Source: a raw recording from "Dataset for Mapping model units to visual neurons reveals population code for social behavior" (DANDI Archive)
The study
The authors ask how lobula columnar (LC) visual neuron types together encode the sight of a female and guide a male fly's courtship. They combine behaviour of males with silenced LC types, a neural network model and calcium imaging.

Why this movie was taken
It is one of many recordings made to measure visual responses in five types (LC6, LC11, LC12, LC15, LC17); this file does not name its type. A head-fixed male Drosophila, 4-7 days old, stood on an air-supported ball; a screen on his right showed moving spots and an animated female changing size, position and rotation. The bright tissue is an optic glomerulus (right hemisphere), the massed axon terminals of one LC type, expressing GCaMP6f (brighter when calcium rises). Single-plane two-photon imaging. Left: fluorescence. Right: smoothed rise above each pixel's 25th percentile in this clip, black 0 to white 67 raw units (brightest tissue averages 134). The clip is a 59.7 s excerpt of a longer session: 200 frames, 0.3 s apart, each averaging 15 raw frames. Sideways motion was corrected; depth motion and bleaching were not. Stimulus times and scale are not recorded; speckle is photon noise. The clip was not chosen for its content and may be uneventful.

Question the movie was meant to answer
Does calcium in these terminals change during the visual session, and if so when, where and by how much?

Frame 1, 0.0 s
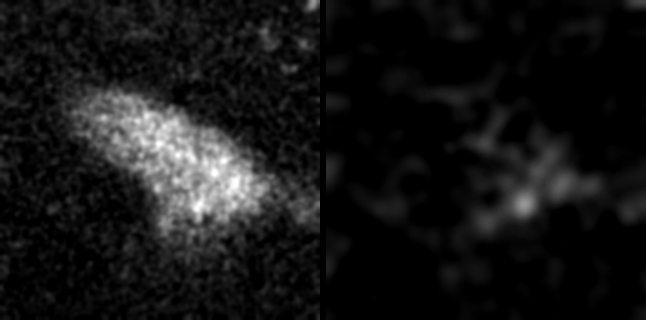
The tissue is an optic glomerulus, where the axon terminals of one lobula columnar type mass together. Each LC neuron spreads its dendrites in the lobula over a small patch of the visual field and sends its axon to this shared neuropil, where for most LC types no retinal map can be detected in the terminals [PMC5293491]. The summed terminals can therefore report that a visual feature is present more readily than where it lies. When an LC neuron depolarises, calcium enters its terminals through voltage-gated channels and drives transmitter release onto central neurons that help guide behaviour. GCaMP6f brightens with that calcium. The experiment asks how strongly spots and a moving female figure recruit this type.

At the start, the terminals of the narrow half are close to their low level for this clip, while those of the broad half average about a tenth above theirs. The elongated glomerulus stands out from the dark surroundings because its terminals contain GCaMP6f, and that resting brightness alone does not mean firing. The strongest patch in the broad half reaches a bit over half of full scale. Single patches can be photon noise, but an excess averaged over half the glomerulus is less likely to be. It could be residual calcium in part of the population, or a plane that happens to cut that end where it is bright. A visual response would more convincingly appear as a coordinated rise across both halves.

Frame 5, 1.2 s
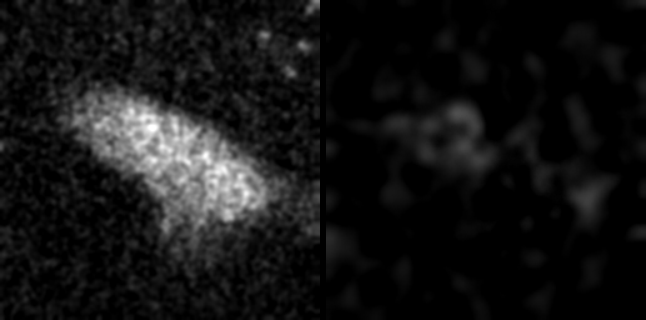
The terminals show no coordinated calcium rise over this 1.2 s; instead the two halves move in opposite directions. The broad half loses about a tenth of its brightness, the side lobe about as much, and the thin process beyond the broad tip, possibly part of the axon tract, about a third, while the narrow half gains several percent. The strong patch in the broad end is gone as a distinct peak by 0.3 s, and weaker patches keep changing place, as photon noise would make them.

The see-saw itself is larger than the flicker of either half. Calcium clearing from terminals of the broad end could explain part of it, since GCaMP6f can dim within several hundred milliseconds. A small tilt or depth shift of the brain is more likely, because the lobe and process fade with that end just as the opposite end brightens, and clearing calcium would not brighten it.

Either no effective stimulus was present or this type was not measurably recruited; without stimulus times, the quiet cannot distinguish them.

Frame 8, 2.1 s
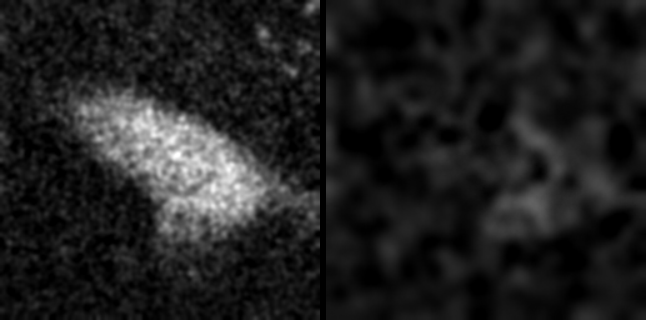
The terminals still show no clear, shared calcium rise. What changes by 2.1 s is a flank of the glomerulus: a side lobe that was dim and frayed at 1.2 s becomes brighter and better defined, and a thin process leaving the nearby tip, possibly part of the axon tract, stands out more clearly. The rise there reaches only about a third of full scale, while the main body barely brightens.

Calcium entering a subset of terminals could do this, but a small movement of the brain in depth is more likely. The lobe's outline changes along with its brightness, and the small bright spots outside the glomerulus change too, as if the plane now cuts different tissue. Fly movement could cause such a shift.

The map also lifts faintly at 1.8 and 2.1 s beyond the glomerulus, where these terminals are absent, so that part is not their calcium; stray light, perhaps from the screen, is one possible source. A response confined to the lobe would need to rise and decay without its shape changing.

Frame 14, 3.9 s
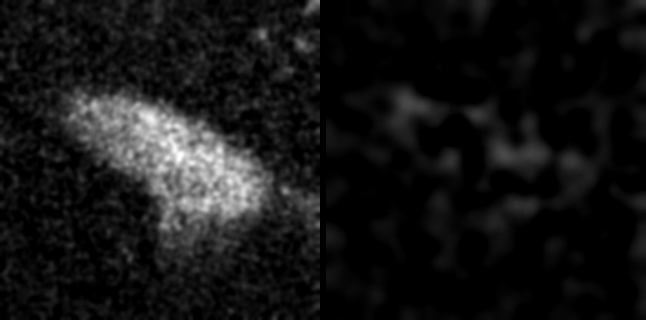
The glomerulus still shows no shared calcium rise, so through 3.9 s this LC population has not been measurably recruited as a whole. The weak rise in the side lobe does not develop into a response. It nearly vanishes at 2.7 s, returns faintly from 3.0 to 3.6 s, and is mostly gone at 3.9 s, when the lobe looks frayed again while the main body keeps its brightness.

A calcium transient in a fixed set of terminals should rise quickly and then decay in place. This lobe instead comes and goes with its outline, which favours small depth movements carrying its edge in and out of the plane, though weak intermittent input to a few terminals cannot be excluded. Patches in the main body at 3.9 s are no stronger than the earlier flicker.

The faint lift outside the glomerulus has also largely gone by 3.9 s, so part of the dimming could be a field-wide change in background light rather than falling calcium.

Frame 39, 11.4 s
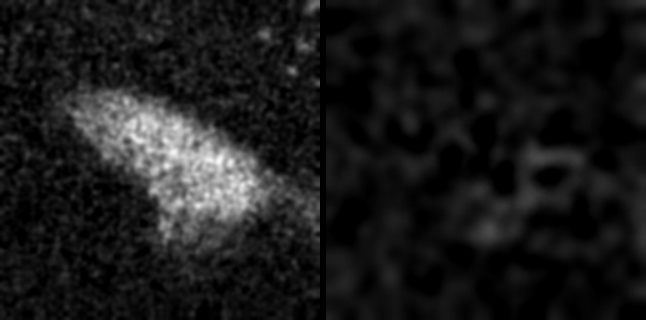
The LC terminals still show no sustained, shared calcium rise through 11.4 s. Weak patches favour the broader half of the glomerulus but keep changing place. The closest to a coordinated change comes at 7.8 s, when much of that half lifts to about a third of full scale while the narrow end stays low. It has largely broken up by 9.0 s. A brief, weak calcium rise in some terminals is possible, but the surroundings lift faintly too, so background light may contribute.

At 9.0 and 10.2 s the side lobe and the process leaving the nearby tip stand out together, as they did at 2.1 s, then weaken by 11.4 s. If the process is the axon tract, spikes could raise calcium in both. Repeated depth movement remains more likely, because the lobe's outline and the small spots outside change as well. The main body keeps its brightness, giving no sign of strong drive to this population.

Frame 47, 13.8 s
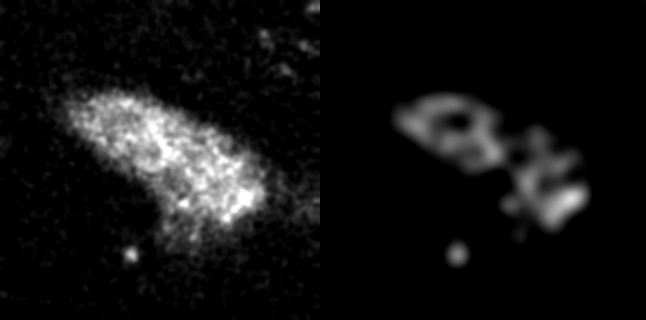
The LC terminals now begin their first clear calcium response. Through 13.2 s they stay near rest. The narrow half and the tip of the broad end lift by about a tenth at 13.5 s, and by 13.8 s both halves brighten together, by about a fifth to a third. The tip of the broad end reaches roughly 80-90% of full scale, most other risen parts about half, and a pocket in the narrow half barely changes. Unequal drive to terminals of different LC neurons could make such patches, although noise contributes.

The whole field darkens from 12.9 s and keeps darkening, by roughly 13 raw units at 13.8 s. Lost stray light cannot brighten terminals; it is subtracted from them, so the map understates the rise. The side lobe, which looks almost unchanged, has probably gained a little once that loss is allowed for. The darkening may mean the screen changed, which is only a guess without stimulus times.

A depth shift does not explain the event well. The process beyond the tip and most outside spots change only by about the light lost, and the glomerulus keeps its outline. One isolated spot, faintly present at rest, flares at 13.8 s; it may be a small process of its own with rising calcium. Decay in place would strengthen the calcium reading.

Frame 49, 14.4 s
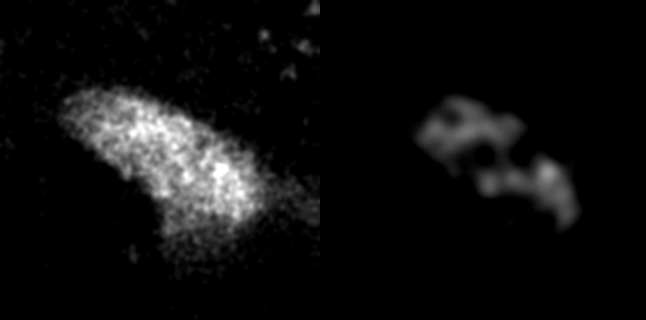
The terminals' response peaks at 14.1 s and is falling by 14.4 s, a brief event shared by both halves of the glomerulus. A short burst of input probably opened calcium channels in many LC axons, and pumps and buffers then began clearing the calcium. The field has darkened by about 18 raw units at the peak, so the map reads low. Allowing for that loss, each half gained about 36 to 40 raw units, 30 to 38% of its resting brightness, and nearly all of the main body took part. The side lobe gained perhaps a quarter, close to its usual scatter, while the process beyond the tip, if it is the axon tract, gained nothing measurable.

By 14.4 s about 60% of the rise remains. Parts that look back at rest in the map, such as the middle, still lie above their usual level once the lost light is restored. Patches on the broad end change place between 13.8 and 14.4 s, so fine patterns should not be read as fixed groups of axons.

The isolated spot also dims in place, already well down at 14.1 s. Since the other outside spots and the process hold steady apart from the lost light, calcium in a separate small process explains it better than a depth shift.

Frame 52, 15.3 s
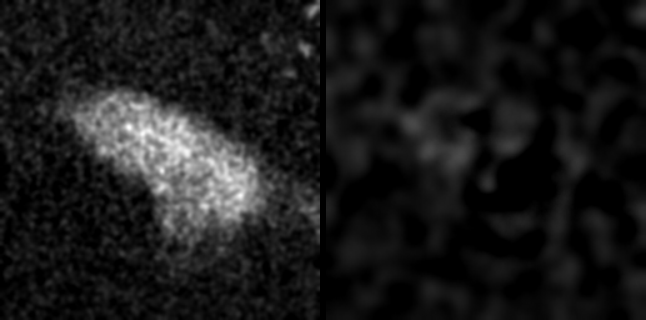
The terminals clear their calcium over about a second and are close to rest by 15.3 s. The map looks nearly empty at 14.7 s, but the field is then at its darkest, and the lost light hides what is left. Allowing for it, roughly a third of the peak rise remains at 14.7 s and under a fifth at 15.0 s. The rise therefore halves in about 0.5 s, which is plausible for GCaMP6f and suggests the input was short. The outline of the glomerulus hardly changes as it dims, which favours falling calcium over a depth shift.

The surroundings regain their light abruptly at 15.0 s. Patches in the narrow half then reach about 40% of full scale, but this is the weak end of the same decay, uncovered by the returning light, rather than a second response. The narrow half stays slightly bright and the broad half slightly dim at 15.3 s, much as before the event, so a small tilt probably adds to the difference between them.

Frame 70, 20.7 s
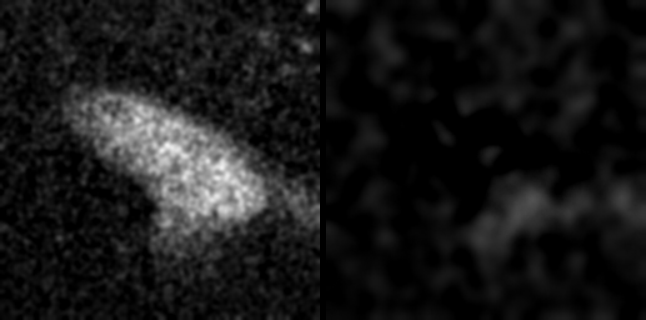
The LC terminals return to rest and are not recruited as a population again through 20.7 s. By 16.2 s the weak patches in the narrow half have mostly gone, and the surroundings dim slightly with them. The narrow half stays only marginally bright, so nothing here suggests a second calcium response. Patches at 17.1 s reach about a third of full scale but do not hold their place.

A slower change then gathers at the broad end. From 18.9 s a weak rise appears near its margin with the side lobe, and by 20.7 s it spans that margin, part of the lobe and the process beyond the tip, at about a third of full scale, while the narrow half stays low. Sustained weak input to a subset of axons could do this. A slow depth drift is more likely, because the tip extends slightly farther, the lobe fills out and the outside spots change too.

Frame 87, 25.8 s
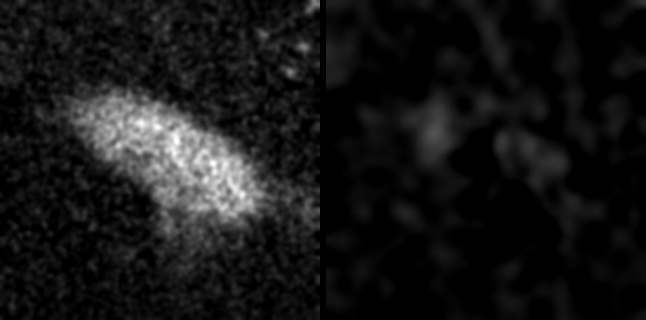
The LC terminals stay at rest as a population, and no later rise approaches the brief shared event around 14 s. The weak rise along the broad end, lobe and adjoining process has broken into scattered patches by 21.6 s. Sustained input to a fixed set of axons therefore looks less likely, and the slow depth drift proposed earlier should be revised to a brief, reversible shift.

The nearest thing to renewed activity is in the broad half, where patches gather at 24.0 s and reach about a third of full scale near the base of the side lobe at 24.9 s. Weak calcium entry into a few terminals could contribute. By 25.8 s, however, that region is back at its low level, and faint patches lie instead in the narrow half and along the opposite margin. The lobe and outside spots also vary, so noise and small depth movements explain these changes better than a response spreading between terminals.

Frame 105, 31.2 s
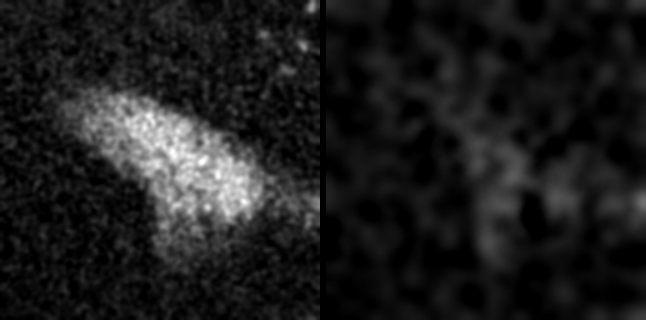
The LC terminals stay at rest as a population through 31.2 s, and the brief event near 14 s remains the only clear shared calcium rise so far. Patches in the middle of the glomerulus reach about a third of full scale at 26.7 s but have mostly gone by 27.6 s. Others gather in the broad half at 30.3 s and have changed shape by 31.2 s. Such short-lived, shifting patches fit noise better than input to a fixed set of axons.

At 30.9 and 31.2 s both halves lie about 3 to 6% above their usual level. Weak calcium entry spread over many terminals is possible, but the lift is only about twice the usual scatter and far below the earlier event. At 31.2 s the side lobe and the process beyond the tip are also bright, at about a third of full scale, while part of the broad end between them stays low. Calcium in a few axons and their terminals could link the two. A small depth shift is more likely, since the lobe fills out and the outside spots change. The surroundings lift by only about one raw unit, too little for stray light to matter.

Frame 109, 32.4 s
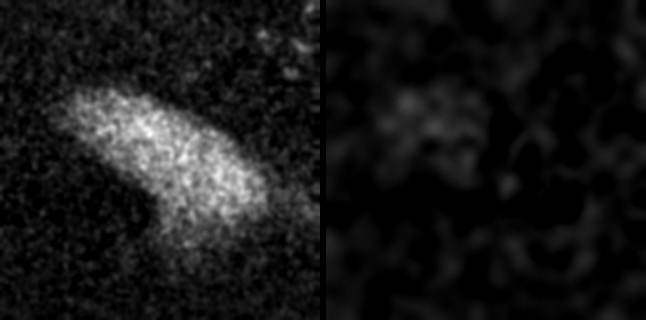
The LC terminals stay at rest as a population, and the joint brightening of the side lobe and the process beyond the tip does not become a response. The lobe's local patch weakens by 31.5 s, while a patch on the process lasts through that frame and fades by 31.8 s. This weakens the idea that a few active axons and their terminals linked the two, although axon and terminal calcium need not clear at the same rate. The outside spots change from frame to frame, so small depth movements remain the likelier cause.

Patches at the broad end reach about a third of full scale at 31.8 s, then break up and are nearly gone by 32.4 s, leaving only weak ones in the narrow half. The broad half drops by about a tenth in that time while the narrow half changes by only about 1%, and the surroundings shift by no more than two raw units. Lost stray light therefore cannot explain the drop. Calcium clearing from some broad-half terminals is possible, but the unequal change again suits a small tilt.

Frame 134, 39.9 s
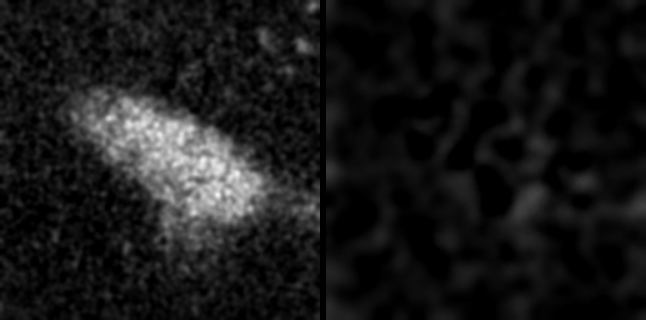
The LC terminals stay at rest as a population through 39.9 s, with no clear rise shared by both halves at any time in this stretch. Instead the weak signal swaps ends. From 35.7 to 36.3 s patches gather in the narrow half at roughly 40% of full scale while the side lobe stays low. By 37.5 s that half has dropped, and the broad half, lobe and process beyond the tip have risen to a similar level. The rise there is weaker at 38.7 s and mostly gone by 39.9 s.

Input shifting from one group of LC axons to another could do this, and the lobe and process brightening together again keeps weak axonal activity possible. A small tilt or depth shift is more likely: the lobe is faint at 36.0 s and better defined at 37.5 s, just as the outside spots blur and dim.

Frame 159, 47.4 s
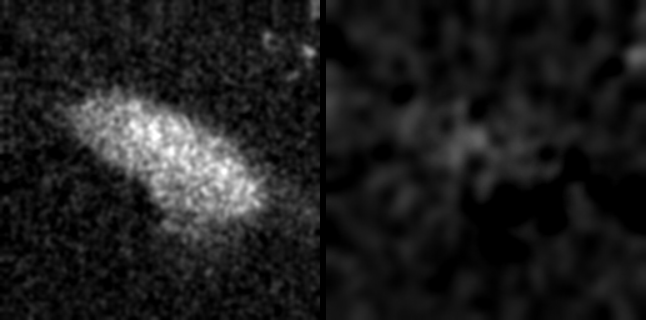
The LC terminals stay at rest as a population through 47.4 s, with no shared rise at any time in this stretch, and the weak signal again favours one end and then the other. At 42.3 s many patches in the broad half reach roughly 40% of full scale while part of the narrow half stays at its low level. The process beyond the tip does not rise with them, so weak calcium entry into some terminals is possible. The outside spots sharpen at that moment, however, so a depth shift could also explain it. By 43.8 s the patches have scattered, and at 45.0 s almost the whole glomerulus is at its low level.

At 47.4 s the middle and narrow half lift to about a third of full scale, while the lobe and process fade together. That opposite change, along with one outside spot brightening, favours a tilt or depth shift over input moving between axons. The surroundings lift unevenly too, so stray light may add a little to it.

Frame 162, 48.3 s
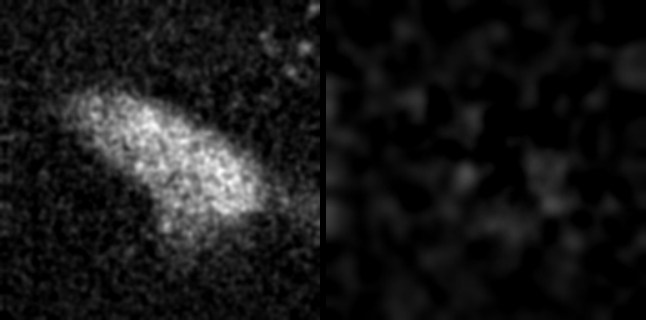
The LC terminals stay at rest as a population, and the weak lift in the middle and narrow half ends within about a second. At 47.7 s the narrow half still reaches about a third of full scale although the surroundings have darkened slightly, so stray light cannot explain all of it. By 48.0 s the lift has broken into patches, some now at the broad end, and by 48.3 s only faint ones remain. Averaged over the half, the signal sinks smoothly, by about 7% over 0.9 s, which is not mere scatter. Calcium clearing from local terminals could do that.

However, the side lobe regains about a third of its brightness in the same 0.9 s, the process beyond the tip becomes visible again from 47.7 s, and the broad half recovers slightly. The outside spots also change. One end fading as the other returns supports the small, reversible tilt or depth shift suggested earlier rather than input moving between axons.

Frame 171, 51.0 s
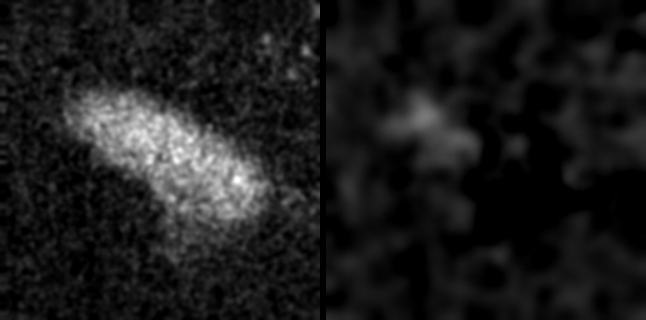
The LC terminals stay near rest as a population, and by 51.0 s the narrow half has brightened alone as the broad half sinks. A weak patch in the broad half and the base of the lobe at 48.6 s breaks up by 49.2 s, and at 49.8 s almost the whole glomerulus is at its low level. The narrow half then climbs gradually, and at 51.0 s one connected area there reaches roughly 45% of full scale. Averaged over the half, this is only about 5% above its usual level, while the broad half lies about a tenth below its own.

Because neighbouring terminals brighten together, calcium entering a local group of axons is possible. The surroundings have lifted since 50.1 s, but too weakly for stray light to supply the whole rise. A tilt or depth shift is more likely, since the side lobe loses about a fifth of its brightness and the process beyond the tip more than a quarter as the narrow half brightens, much as at 47.4 s. Calcium entry at one end would not dim the other.

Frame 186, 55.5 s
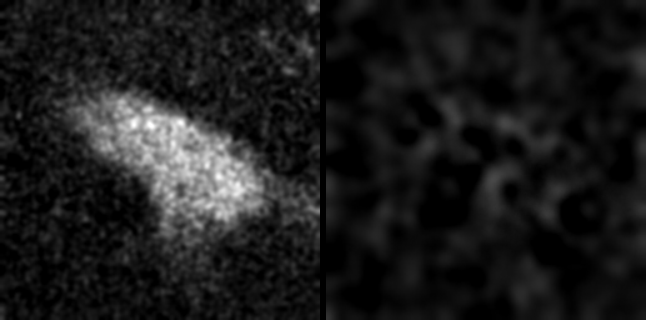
The LC terminals return to rest as the narrow half loses its rise over roughly 2 s, with no shared response following. The area peaks at 51.3 s, when the broad half, lobe and process are at their dimmest, weakens by 51.6 s, breaks into separate patches of about a third of full scale at 52.5 s, and is mostly gone by 53.4 s. Fading near the original site keeps weak calcium entry into local axons possible. However, the broad half, lobe and process recover by 52.8 to 53.4 s as the narrow half fades, and by 55.5 s the narrow tip has dimmed while the process stands out. This supports a tilt or depth shift.

The surroundings darken again from 53.7 s, deepest at 54.6 s and recovering by 55.5 s, about half as deeply as near 14 s. The map then reads low by up to about 9 raw units. Even allowing for that, the terminals rise by no more than a few percent, within their usual scatter. If this darkening marks a screen change, as guessed near 13 s, it did not measurably recruit this population, although a shallower change may not be the same stimulus.

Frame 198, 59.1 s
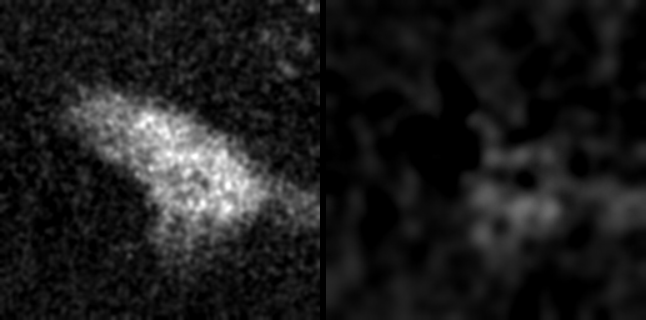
The LC terminals stay near rest as a population, while a weak rise favours the broad half and the base of the side lobe. Its patches reach about 40% of full scale at 56.1 s and shift from moment to moment, but the broad half as a whole stays around 3% above its usual level from 56.1 to 59.1 s. A lift lasting 3 s in one region is not noise alone, and weak, sustained or repeated calcium entry into some axons is possible.

The process beyond the tip is up as well, which would suit active axons feeding these terminals. But the narrow half sinks by about 6% over the same 3 s and looks thinner by 59.1 s, the reverse of 51.0 s, and the outside spots dim around 58.5 s. A slow tilt or depth drift therefore remains more likely.

The brief event near 14 s is still the only clear shared calcium response; without stimulus times, its cause cannot be assigned.

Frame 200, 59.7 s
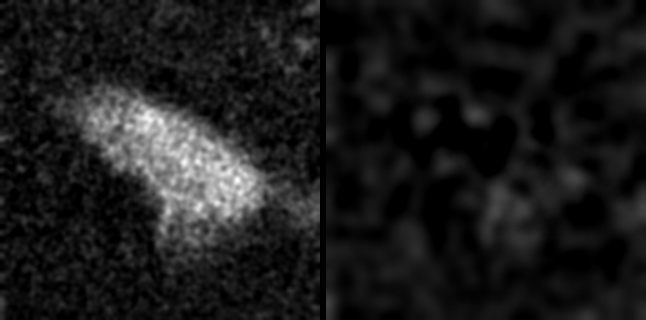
The LC terminals end the clip near rest, as the weak rise in the broad half partly fades over 0.6 s. Its strongest patches drop from about 40% of full scale to roughly a quarter by 59.4 s, staying near the base of the side lobe, and at 59.7 s a faint remnant lies there and in the lobe, with small isolated patches elsewhere. Averaged over the half, the drop is only about 2%. Fading near the same place would fit calcium being cleared from a few terminals. However, the process beyond the tip fades by about a tenth as the narrow half holds or regains a little, so a small tilt or depth shift explains it at least as well. The surroundings hardly change, so stray light plays no clear part.

Over the minute, the answer is therefore a mostly quiet population, with one brief, probable calcium response near 14 s, about a third above resting brightness in both halves. Weaker local activity cannot be separated from movement and noise, and the quiet does not show that this LC type ignores the stimuli.

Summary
Each lobula columnar (LC) neuron samples a small patch of the visual field through dendrites in the lobula and sends its axon to a shared optic glomerulus. Depolarisation opens calcium channels in the terminals, driving transmitter release onto central neurons, and GCaMP6f brightens with that calcium. Here the terminals stayed near rest for most of the minute. One event clearly involved both halves: it began at 13.5 s, was widespread at 13.8 s, peaked at 14.1 s, and decayed over about a second, close to rest by 15.3 s. A short burst of input to many axons, followed by calcium clearance, is the probable cause. Weaker rises came and went at one end or the other, notably in the narrow half at 51.0 s and the broad half at 56.1 to 59.4 s. In most of them one end, with the side lobe and adjoining process, dimmed as the other brightened, so small tilts or depth shifts are the likelier cause. Bright resting tissue reflects indicator content, not firing.

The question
The movie answers it partly. Calcium very probably rose once, from 13.5 s to about 15.0 s, in both halves. The field darkened by about 18 raw units during the event, which hid part of the rise; allowing for that, each half gained about 36 to 40 raw units at 14.1 s, 30 to 38% of its resting brightness. About a third of the rise remained at 14.7 s, when the map looked nearly empty. The side lobe probably joined weakly, and the process beyond the tip did not. A steady outline and the absence of change in that process and most outside spots, apart from lost light, argue against depth movement. No other frame in the clip comes near this size: other whole-glomerulus changes stay within about 6%. Without stimulus times, neither the event nor the quiet can be tied to a visual feature.

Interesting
1. Nearly the whole main body joined the response, yet its patches shifted between 13.8 and 14.4 s. In most LC types the terminals show no detectable retinal map [PMC5293491], so even local visual input could appear scattered across the glomerulus. Confidence that the patches mean unequal drive is low, since noise contributes. Fast volumetric imaging with a calcium-insensitive red marker, during spots at mapped positions, would test whether a pattern repeats.

2. The surroundings darkened from 12.9 s, deepened through the event and brightened abruptly at 15.0 s. If a dark figure filled the screen, the terminals might have responded to it. Confidence is low: a shallower darkening at 53.7 to 55.2 s brought no clear response, and in the recording of another fly of this dataset (rec_16055784), whose LC type may differ, a similar darkening lowered the tissue without a visible response. Synchronised stimulus records and repeated luminance and looming steps would test this.

3. One small isolated spot, faintly present at rest, flared at 13.8 s, a frame before the glomerulus peaked, and dimmed in place. It may be a separate process that became active at the same time. Confidence is low to moderate, since a single brief event was seen; tracing labelled neurites and imaging the spot through repeated responses would show what it is and whether it leads the terminals.

